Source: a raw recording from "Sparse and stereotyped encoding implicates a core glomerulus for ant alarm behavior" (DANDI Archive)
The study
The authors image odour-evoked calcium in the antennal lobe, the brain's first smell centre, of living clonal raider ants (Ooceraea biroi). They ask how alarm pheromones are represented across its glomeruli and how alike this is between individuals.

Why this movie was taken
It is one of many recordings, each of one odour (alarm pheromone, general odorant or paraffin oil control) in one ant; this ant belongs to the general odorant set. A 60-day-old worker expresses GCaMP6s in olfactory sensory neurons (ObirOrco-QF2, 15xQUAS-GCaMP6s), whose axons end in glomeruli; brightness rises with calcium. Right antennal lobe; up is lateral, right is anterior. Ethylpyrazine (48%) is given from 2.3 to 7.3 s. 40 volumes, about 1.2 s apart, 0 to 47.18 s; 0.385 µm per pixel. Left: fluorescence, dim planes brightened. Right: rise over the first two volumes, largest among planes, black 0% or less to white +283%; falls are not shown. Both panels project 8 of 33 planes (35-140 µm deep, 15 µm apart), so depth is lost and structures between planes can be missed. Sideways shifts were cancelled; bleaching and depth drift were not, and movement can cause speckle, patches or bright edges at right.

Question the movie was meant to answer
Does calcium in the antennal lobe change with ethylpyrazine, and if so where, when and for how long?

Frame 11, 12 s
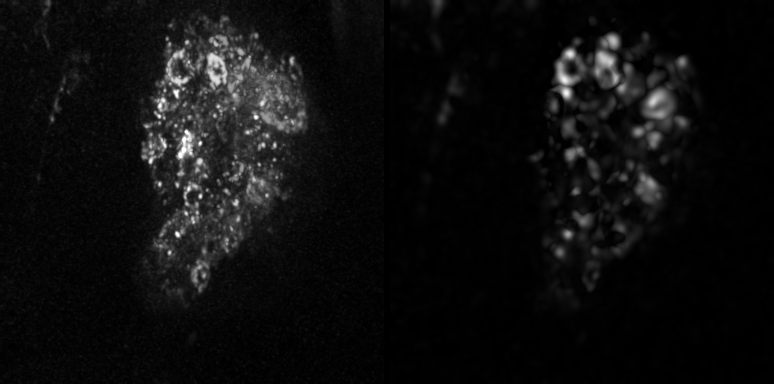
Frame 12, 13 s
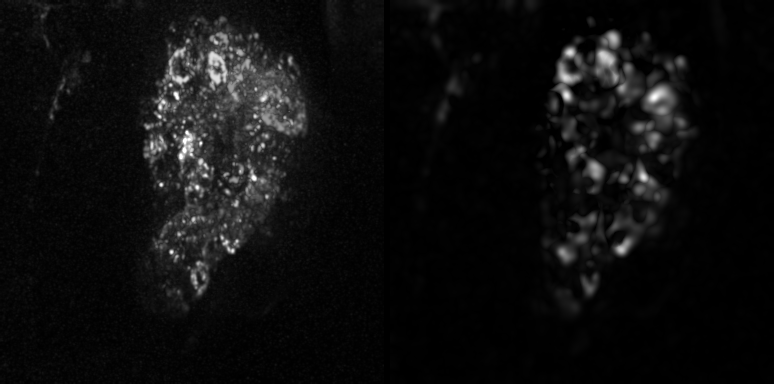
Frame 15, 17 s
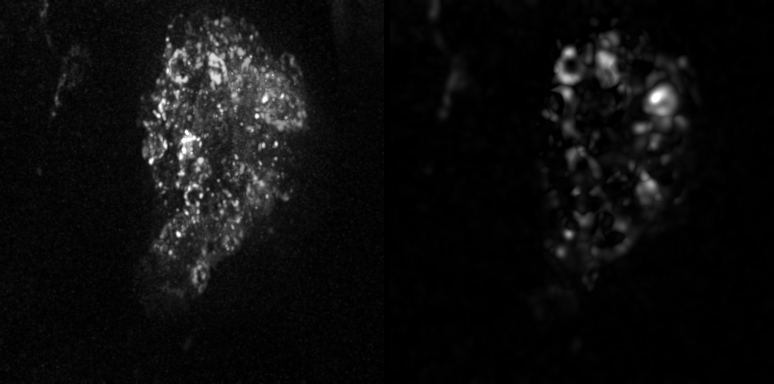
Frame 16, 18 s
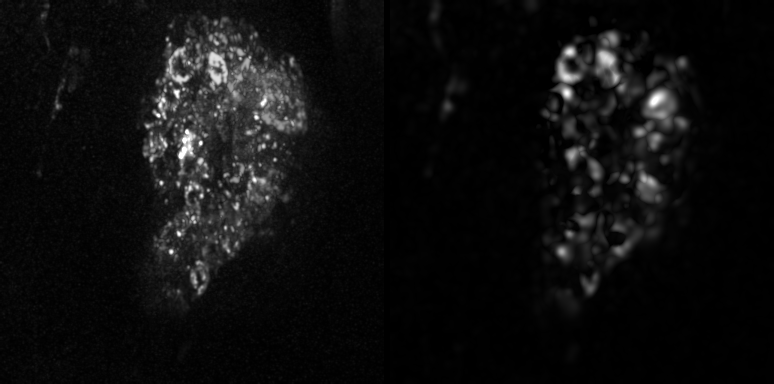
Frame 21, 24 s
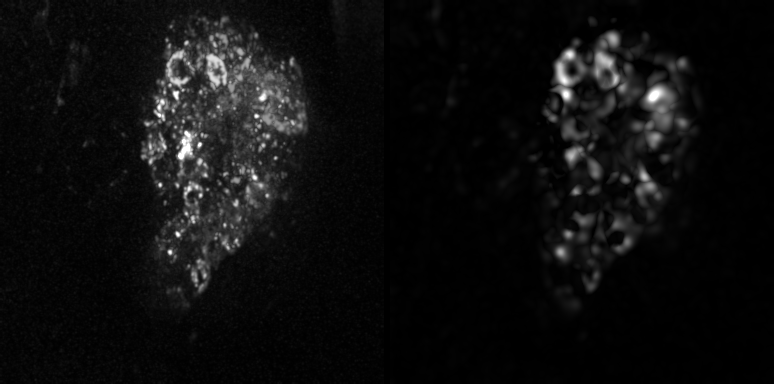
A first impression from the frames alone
Sensory-axon calcium climbs mainly after a 5 s ethylpyrazine pulse and stays high almost 40 s later. Seen: the anterolateral terminals fill in from about 8 s, when delivery has just ended. They reach the top of the map's scale by about 15 s and are still intense at 47 s, when the lobe is near its pre-odour depth and most other rises are gone. Known: GCaMP6s decays over about a second or a few seconds, so the indicator alone should not hold a plateau this long. Inference: odour may linger in the antenna, receptors may keep firing, or calcium in the axon terminals may clear slowly or be held by local presynaptic input. Most of the rise falls after the pulse, so a standard odour-window average would miss its peak.

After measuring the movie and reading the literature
One ant smell-centre spot stays lit long afterwards
After a five-second puff of concentrated ethylpyrazine, one small spot in the front outer part of a clonal raider ant's smell centre grew brighter after the puff and was still bright some 40 seconds later in all four recordings (three ants), but whether the odour lingered or the nerve cells stayed active was not tested.

The tests that would settle the cause, an oil control, odour measured at the antenna and a lower dose, could not be run. What can be settled is whether the signal is real, and it is: a small anterolateral spot of sensory axons grows after an ethylpyrazine pulse and remains late in 4 of 4 ethylpyrazine movies, 3 of 3 ants.

In the main movie it is only 20% above baseline at pulse end, half-maximal at 10.9 s, and 168% at 47 s. The lobe shifts in depth at about 6 s, lighting many rings falsely. At matched starting depth five sampled positions drop to 6-20%, but the spot stays at 168%. The left panel, which is not normalised to baseline, agrees: 93 to 132 at the spot, no rise in the rest of the lobe. A maximum projection of every third plane could still merge neighbours or hide other responders, and the first-two-volume baseline makes percentages noisy; it could not easily make newly bright terminals or the ring and two-lobed body in ants B and C.

The repeats narrow the claim. Start near or after pulse end holds in 2 of 4 movies; ant C starts within the pulse. The same ant's second trial is weaker (76%) and falls by about a third by 33-40 s. Ant C's growth to about 600% comes with imperfect depth match. A second spot persists at 65% in the main movie. Propionic acid has an unsteady 79% maximum elsewhere, and 3-hexanone outlasts its pulse broadly. Odour specificity is thus not established, and homology of the spot rests on position.

Timing is partly delivery: the laboratory's follow-up takes frames 1-5 as pre-response baseline and frames 9-14 as peak, a window that catches this response. Persistence is the part to explain. With 48% odour, the simplest inference is lingering odour seen longest by the most sensitive neurons. Intrinsic causes remain open: fly receptors can fire for minutes after particular odours, and strong odour prolongs terminal calcium beyond voltage. Faster decline of neighbours in ant C is the main evidence for them.

The nearest opened paper is PMC4994068. New is the repeatable location in an ant and the time scale. The source paper was unreadable; the follow-up passages read do not describe it. I score it as a real new case of a known kind, cause undecided.

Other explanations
1. Depth, motion or projection artefact. Seen for many rings in the main movie. Against it for the hot spot: matched volumes at both depths, terminals newly visible, and the unnormalised left panel rising (93 to 132, 65 to 105, 109 to 178, 50 to 191) while the rest of the lobe changes by -1 to -5 or +2 units. The maximum projection could still merge two structures at different depths, or choose a different plane at different times. Likelihood 0.05.
2. Lingering or slow odour. Not tested; leading at 0.55. For: broad 3-hexanone outlasting; persistent weaker spots. Against as full account: different courses within ant C.
3. Slow receptor termination. For: receptor-specific tonic firing for minutes in Drosophila, likened by its authors to pyrazine ligands. Against: no spikes recorded; different receptors and species. 0.22.
4. Calcium clearance or indicator saturation. For: at high dose fly terminal GCaMP6f outlasts voltage. Against: continued rise in ant C would not come from slow clearance alone. 0.18.
5. Oil, air or general excitation. Not tested, because no oil movie was offered. The follow-up's Methods say ants were first given oil and checked for constant baseline, which argues against it.
6. Leftover elevation from earlier trials. Parts of the spot are already bright at the start of the second same-ant trial; trial order is unknown. Untested.

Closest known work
NEAREST: PMC4994068 (opened): in Drosophila, strong odour prolongs peripheral firing and makes terminal GCaMP6f outlast terminal voltage. Same: sensory terminals, high dose, calcium outlasting the pulse. Differs: 1 s pulses, quantified 1.5 s after the pulse.
PMC4735300 (opened): receptor-specific tonic firing for minutes after 0.5 s of certain odours; compares these to pyrazine ligands. Differs: fly, spikes, mainly Or42b and esters.
PMC11265976 (opened): same ant, indicator and odour; notes slower decline of 3-hexanone responses in PGb in old ants; not this spot.
PMC5960692 (opened): prolonged, odour- and glomerulus-specific post-odour calcium in fly axons with measured sharp pulses; shorter scale and lower dose.
PMC6581506 (opened): terminal calcium sustained while odour is present.
PMC3787389 (opened, word search): mentions variable kinetics only. PMC3499765 (opened): receptor-dependent dynamics, much shorter.
LEFT AS NEW: a repeatable anterolateral spot in ants with post-pulse growth and tens of seconds of persistence to ethylpyrazine.

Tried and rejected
Depth explanation of the hot spot: rejected by matched volumes. Display saturation: rejected as the source of the plateau. Registration of the same-ant movies: not decisive (r 0.51-0.52); the registered disc in the second ethylpyrazine trial misses the spot and gives mostly 11-45%. Automatic hot-spot choice in the propionic acid and 3-hexanone movies picked other structures. Strong odour specificity: not established, because the propionic acid movie has an unsteady 79% maximum in the same broad window. 'Most other rises are gone': better read as the lobe returning to its starting depth. 'A standard window would miss it': not so for the follow-up's window.

